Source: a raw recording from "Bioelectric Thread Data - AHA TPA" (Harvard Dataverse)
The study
Fibrin threads seeded with human iPSC-derived cardiomyocytes (WTC-GCaMP6f line) are meant to carry excitation between pieces of heart tissue. The collection covers threads in culture, a thread bridging two engineered tissues, and sutures in a rat heart. This set was made to test delivery by suturing into an isolated, Langendorff-perfused healthy rat heart.

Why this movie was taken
It is one of several non-independent trials on one heart, which received three sutures in turn; here suture 3, left ventricle. Left: raw fluorescence, grey (inferred green camera, gamma 0.7). Right: dF/F, 0-31.1%, square-root scale, black-purple-orange-pale yellow, against a running 4 s baseline, lightly smoothed, damped in dim areas. The channel mixes GCaMP6f calcium (human cells only) with weak di-4-ANEPPS voltage signal from the rat heart (1-2%, brightening on depolarisation). Eight triggers: 0.53 s, then every 2.000 s; a stimulus does not imply a response. Electrode site not recorded (probably the suture); contraction blocker use not recorded. 546 frames of 30 ms (averaged from 1 ms), 0-16.38 s; about 33 µm per pixel before 3x enlargement. Motion is uncorrected: edge or texture flicker can be movement, and glow beside tissue scattered light.

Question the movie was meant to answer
Does fluorescence change during 0.5 Hz pacing, where, and with what timing relative to the stimuli?

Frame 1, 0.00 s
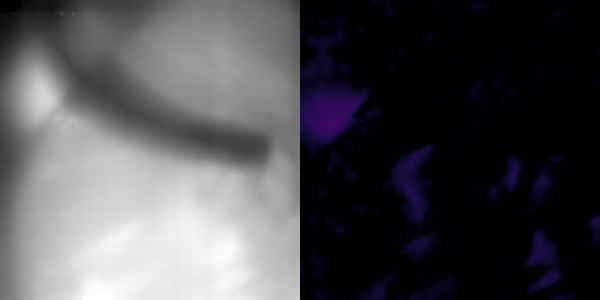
This is a perfused rat left ventricle carrying a fibrin suture seeded with human iPSC-derived cardiomyocytes. The dark, curved, blunt-ended band, roughly 0.4 mm wide, is probably the pacing electrode and not the suture: a band of the same form sits elsewhere on the muscle in a trial of this heart made before the electrode was repositioned. The cell-bearing suture probably lies at or beyond its tip, where the tissue looks faintly uneven. In the rat muscle, sodium entry depolarises each myocyte, gap junctions pass excitation onward, and calcium entering through L-type channels triggers sarcoplasmic reticulum release and contraction. In the human cells the same calcium rise should brighten GCaMP6f, slower and larger than the 1-2% voltage signal of di-4-ANEPPS in the rat membrane. Pacing at 0.5 Hz tests whether the human cells survive suturing and respond to stimuli. Capture of the host would be a separate finding, because cells can be excited on the thread without being coupled to the ventricle.

The first trigger is still 0.53 s away, so nothing here is stimulus-evoked. The tissue beyond the electrode tip shows no clear dF/F signal, consistent with resting human cells, though damping in dim areas could hide a weak one. Faint patches lie over the ventricle and beside the bright tissue at the band's far end. Their streaky shapes suggest textured muscle sitting slightly away from its average position; one frame cannot separate that from voltage.

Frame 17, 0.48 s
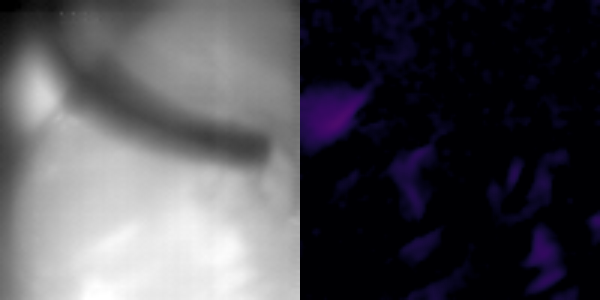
The rat ventricle is already beating on its own, before any stimulus. At about 0.18 s almost the whole muscle brightens by under 1% within a single 30 ms image and is back near its resting level about 60 ms later. The electrode and the bright tissue at its far end hardly change, which argues against lamp flicker. A sharp rise and quick fall without textured edges fit a ventricular action potential reported by di-4-ANEPPS; in other isolated rat hearts the action potential lasts about 42 ms to 90% repolarisation [PMC4848716]. One beat gives no rate. The whole field lights within one image, so neither the direction nor the speed of the wave can be read.

The streaky patches, including the strongest beside the bright tissue, neither spread nor decay, so they probably mark a steady offset from the running baseline, with the muscle sitting slightly away from its average position. The human cells give no calcium transient with the rat beat, so this host depolarisation did not visibly excite them.

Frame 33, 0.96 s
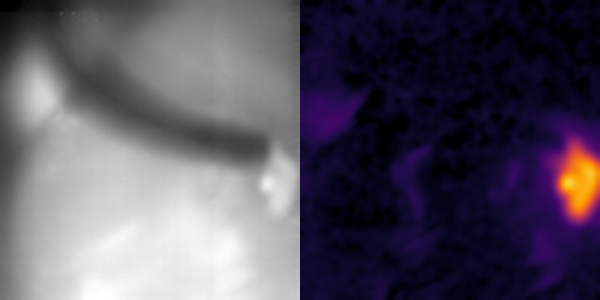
The human cardiomyocytes have fired: a calcium transient begins beside the electrode's blunt tip by 0.57 s, about 40 ms after the first trigger. It spreads away from the tip through a clump roughly 0.8 mm long. Half-rise comes about 0.12 s after the trigger at the first focus, about 0.19 s at the far end and 0.22 s in a small knob on the clump's side, which fires last. This order suggests cell-to-cell conduction at very roughly 0.7 cm/s, although uneven calcium release, depth or scattered light could also stagger the rise. Calcium peaks at about 0.78 s near the tip and 0.84-0.87 s elsewhere, and is falling by 0.96 s, probably as SERCA and Na/Ca exchange clear it. Changes approaching the top of the 31% scale fit GCaMP6f, not di-4-ANEPPS. The electrode stays dark while cells at its tip respond, so the cell-bearing suture lies beyond it.

The rat ventricle beats twice more, with brief broad flashes near 0.52 and 0.85 s, keeping an even spacing of about 0.33 s. The first begins about 10 ms before the trigger, so the stimulus did not cause it and probably reached muscle that was still refractory. The second adds to light scattered from the bright clump. Neither shows capture of the host. The human cells stayed silent at the rat beat of 0.18 s, so the trigger is the likelier cause of their firing.

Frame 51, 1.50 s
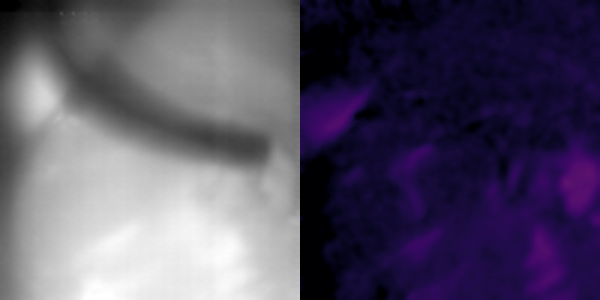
The human cardiomyocytes are relaxing, and their recovery follows the order in which they fired. Calcium halves first beside the electrode tip, about 0.45 s after the trigger, then in the rest of the clump at about 0.52 s and in the side knob at 0.55 s. The transient therefore lasts about a third of a second at half height everywhere, so the knob is late and not slower to clear calcium. The fall is steep until about 1.2 s, losing roughly half its signal every 0.15 s, then slows to a faint residue by 1.50 s. This fits SERCA refilling the sarcoplasmic reticulum and Na/Ca exchange exporting the rest, although GCaMP6f's own calcium unbinding probably lengthens the tail. The cells do not fire again in this interval.

The rat ventricle goes on beating by itself, with broad flashes near 1.18 and 1.50 s while the clump is still dimming, so light scattered from the clump cannot explain them. With those at 0.18, 0.52 and 0.85 s they form an even series about 0.33 s apart, or 180 beats per minute. That regularity points to an intrinsic pacemaker driving the muscle, and the single stimulus did not shift it. Neither rat beat starts a calcium transient in the human cells.

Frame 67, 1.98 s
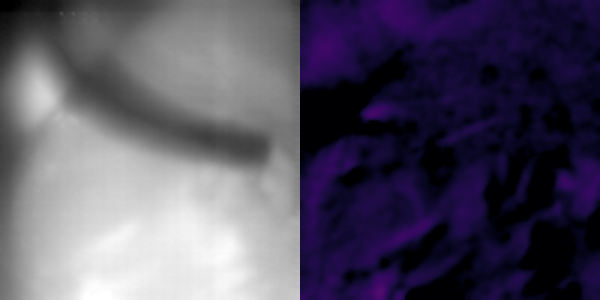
The human cardiomyocytes are finishing their recovery: the clump's last calcium signal fades through 1.83 s and no new transient starts. By 1.98 s the patch left there is uneven and streaked, like the texture around it, so part of it is probably movement and not calcium.

The rat ventricle keeps its own rhythm, with the next broad flash at about 1.85 s, 0.33 s after the one at 1.50 s, and each is gone within about 60 ms. Such brevity and spacing fit intrinsic rat action potentials reported by di-4-ANEPPS. The muscle's texture swings by only a few micrometres, greatest about 0.1 s after a flash, as expected if contraction follows depolarisation. So the heart is contracting at least weakly in this view.

On top of this rhythm the muscle drifts by about 5 µm between 1.5 and 2.0 s, and paired bright and dark streaks strengthen across it and at the bright tissue's edge. The drift spans more than one beat, so perfusion or a shift of the whole heart is more likely than a single contraction. The human cells do not fire with either movement.

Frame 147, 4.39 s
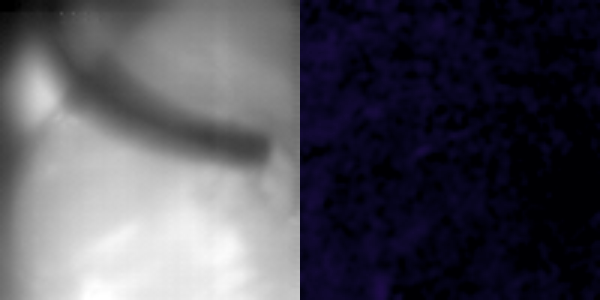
The human cardiomyocytes have answered the second stimulus and recovered again, so the clump beyond the electrode tip responds once to each of the first two triggers. It is resting at 2.37 s, strongly bright by 2.80 s (0.27 s after the 2.53 s trigger), well down by 3.19 s, faint at 4.00 s and indistinguishable from background at 4.39 s. The side knob again lags by about 0.1 s behind the cells at the tip, but rises and falls as quickly as they do once it starts. This repeated order favours late arrival of excitation along a fixed path over slower calcium handling there.

The rat muscle beats seven times in the same period, its broad flashes still about 0.33 s apart; the one at 3.19 s is simply the next in the series. The beat nearest the trigger starts at about 2.52 s, just before it, and the following intervals are unchanged. The stimulus that excites the human cells therefore neither adds a rat beat nor resets the rhythm. It fell close to the rat muscle's refractory period, so this trigger is a weak test of direct capture. None of the rat beats between stimuli starts a calcium transient in the clump.

The drift that began near 1.5 s reverses by about 2.4 s, while small beat-by-beat movements continue.

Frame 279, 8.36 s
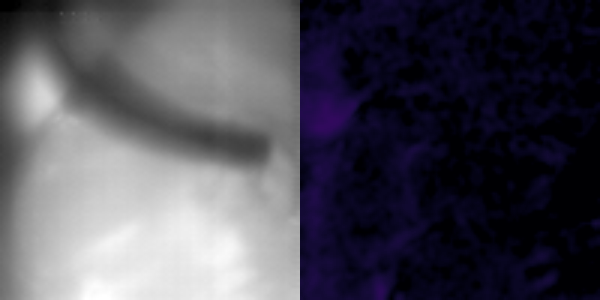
The human cardiomyocytes answer the third and fourth triggers, 4.53 and 6.53 s, with one calcium transient each and recover fully between them. After the third, calcium is rising beside the electrode tip by 4.59 s and fills the clump by 4.80 s. After the fourth, it appears in the same small focus by 6.57 s, 40 ms after the trigger, and has filled the clump by 6.85 s. Half-rise at the focus comes 0.11 s after every stimulus so far, with a scatter of only a few milliseconds. Return to the same starting side at a fixed delay favours local capture and spread through the clump over spontaneous firing. The knob again comes last, and the signal is gone by 8.11 s, so calcium clearance shows no obvious fatigue.

The rat ventricle beats twelve times, still about 0.33 s apart. Its brightening near 6.85 s is one of these beats, added to scattered light from the clump, and the next beat, near 7.17 s, comes on time. The beats near the triggers begin about 20-30 ms before them, so they are not evoked. The human cells ignore the beats between stimuli.

The streak at the bright tissue's edge comes and goes at the rat's beating rate, as expected from small contractions.

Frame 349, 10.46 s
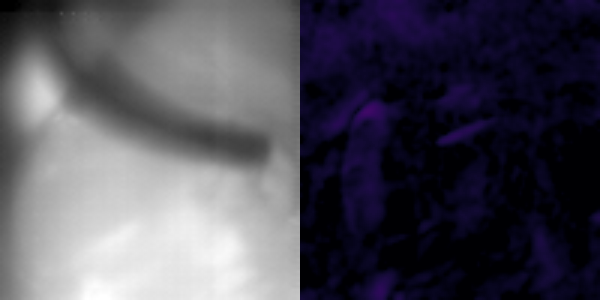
The human cardiomyocytes answer the fifth trigger (8.53 s) with one calcium transient and recover before the sixth. At 8.72 s, 0.19 s after the stimulus, calcium is highest beside the electrode tip and fills a crescent leading away from it, while the side knob is still dim. By 9.05 s the knob has caught up and is slightly brighter than its neighbours. Its own rise is as steep as that at the tip, only about 0.1 s later, so excitation probably reaches it late, through weak coupling or a longer path. The signal is low by 9.41 s and gone by 10.10 s, so calcium handling still shows no obvious fatigue.

The rat ventricle beats six times in this interval, with broad, brief flashes about 0.33 s apart. One begins about 30 ms before the trigger, and the interval after it is unchanged, so host capture is again not seen. The patch just beyond the clump persists while the clump's calcium collapses, so it is probably displaced texture; it brightens further only for an instant with each rat beat.

Between about 9.6 and 10.1 s the muscle drifts by about 6 µm, the bright tissue's edge darkens and a streak appears along the electrode. This resembles the drift near 1.5-2.0 s, about 8 s earlier, which suggests a slow, possibly recurring influence such as perfusion more than a heartbeat. The human cells do not fire with it.

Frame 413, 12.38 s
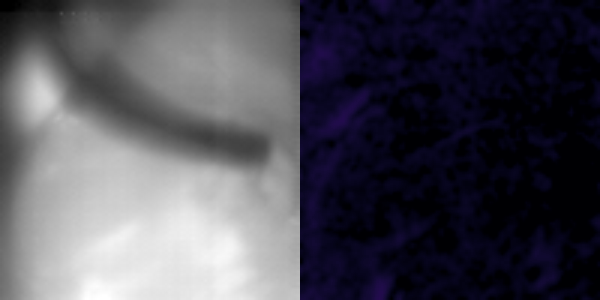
The human cardiomyocytes answer the sixth trigger (10.53 s) with one calcium transient and are at rest again before the seventh. At 10.79 s, 0.26 s after the stimulus, the crescent leading from the electrode tip is near the top of the dF/F range while the side knob is dimmer. By 11.09 s the crescent has lost about 60-70% of its signal and the later-firing knob nearly half, so the knob is now among the brightest parts. By 11.42 s the two have nearly converged, and the clump is back to background by 12.05 s. This convergence favours late activation in the knob over slower calcium clearance there. The whole time course resembles earlier beats, so SERCA and Na/Ca exchange are probably keeping up at 0.5 Hz.

The rat ventricle beats six times at its own interval of about 0.33 s. Much of the haze at 10.79 s is light scattered from the clump, but a rat beat follows at about 10.82 s and brightens the whole muscle for one or two images. The beat before it begins about 40 ms ahead of the trigger, so neither is advanced by the stimulus. The five later rat beats, to 12.15 s, leave the human calcium decay undisturbed.

Streaks on the muscle and electrode weaken by 12.05 s without timing to the stimulus, as the earlier drift reversing or being absorbed into the running baseline would produce.

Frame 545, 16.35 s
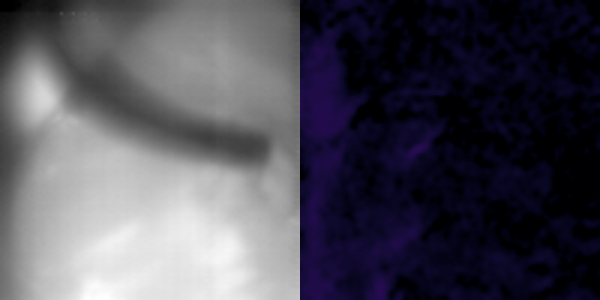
The human cardiomyocytes answer the seventh and eighth triggers (12.53 and 14.53 s) with one calcium transient each, resting in between at 14.37 s. Calcium rises at the same focus beside the electrode tip by 12.57 and 14.58 s, about 40-50 ms after each trigger. The crescent is near the top of the range by 14.85 s, the knob has caught up with it at 15.12 s, and only a trace remains at 15.87 s. Peak size and decay are almost the same as in the earlier beats, so calcium clearance shows no fatigue.

The rat ventricle beats twelve more times, about 0.33 s apart. Its beats have slipped slowly against the stimuli: one began about 10 ms before the first trigger and about 55 ms before the last. The human response meanwhile keeps the same delay from the trigger to within a few milliseconds. The stimulus, and not the rat beat just before it, therefore drives the human cells. The rat rhythm is equally indifferent to the human beats, since no extra or early rat beat follows either transient.

The patch beyond the clump fades by 15.60 s and returns at 15.87 s with the distant bright tissue's edge, in step with the small movements of the beating heart. The human cells stay quiet through the rat beats between stimuli, so no coupling is seen in either direction.

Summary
Human iPSC-derived cardiomyocytes on the suture fire once per stimulus, while the rat ventricle beneath keeps a separate rhythm. Each trigger probably depolarises human cells beside the electrode tip. Calcium entry and sarcoplasmic reticulum release then brighten GCaMP6f, and excitation probably spreads through gap junctions. Calcium appears about 40 ms after the trigger, fills a clump about 0.8 mm long, peaks at about 0.25 s near the tip and 0.3-0.35 s elsewhere, and is almost gone after 1 s. All eight transients are nearly identical and the cells rest between them, so SERCA and Na/Ca exchange probably keep pace at 0.5 Hz. A side knob fires last each time. The rat muscle beats 49 times, a steady 0.332 s apart (about 180 per minute). Each beat is a flash of under 1% lasting about 60 ms, followed by a few micrometres of movement, as expected of di-4-ANEPPS voltage and weak contraction. Slower drifts near 1.5-2.0 and 9.6-10.1 s are probably mechanical. The dark band is probably the electrode.

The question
Yes: fluorescence changes in two places with different timing. In the clump beyond the electrode tip, GCaMP6f rises after all eight triggers, reaching half-height at the first focus 0.113 s after each, with a scatter of a few milliseconds. Over the ventricle, flashes follow the heart's own rhythm. They begin about 10 ms before the first trigger and 55 ms before the last, so they are not evoked, and no trigger advances the next one. Haze near the clump also contains scattered light. Host capture is not seen. These triggers are a weak test of direct capture, because they fell near the rat refractory period (about 35 ms in other isolated hearts [PMC4848716]). In the preceding trial, with the electrode in this position, triggers fell 0.16-0.32 s after rat beats and still did not advance them. Before the electrode was moved, each trigger evoked a rat flash, so capture would have been visible.

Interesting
1. Graft and host run independently. The human cells ignore every rat beat between stimuli, and the rat ignores every human beat. This suggests no effective coupling soon after suturing. Patches grown on rat hearts for three weeks also failed to couple [PMC5705709], while acute grafts in rabbit muscle entrained intermittently [PMC12477673]. Confidence is high that no coupling is visible, low about why. Remote ventricular pacing and a histological look for insulating tissue would test it.

2. Activation crosses the clump slowly, at very roughly 0.7 cm/s, against about 25 cm/s in mature engineered patches [PMC5705709]. This could mean sparse gap junctions, immature sodium current or a winding path. I am sure of the order, less of the speed. Voltage mapping at 1 ms, with connexin-43 staining afterwards, would test it.

3. The side knob lags by 0.1 s, yet its transient rises as fast and lasts as long as at the tip. Late arrival of excitation therefore fits better than slow calcium release or clearance. Confidence in the lag is high, in its cause moderate. Pacing from the knob's side should reverse the order.

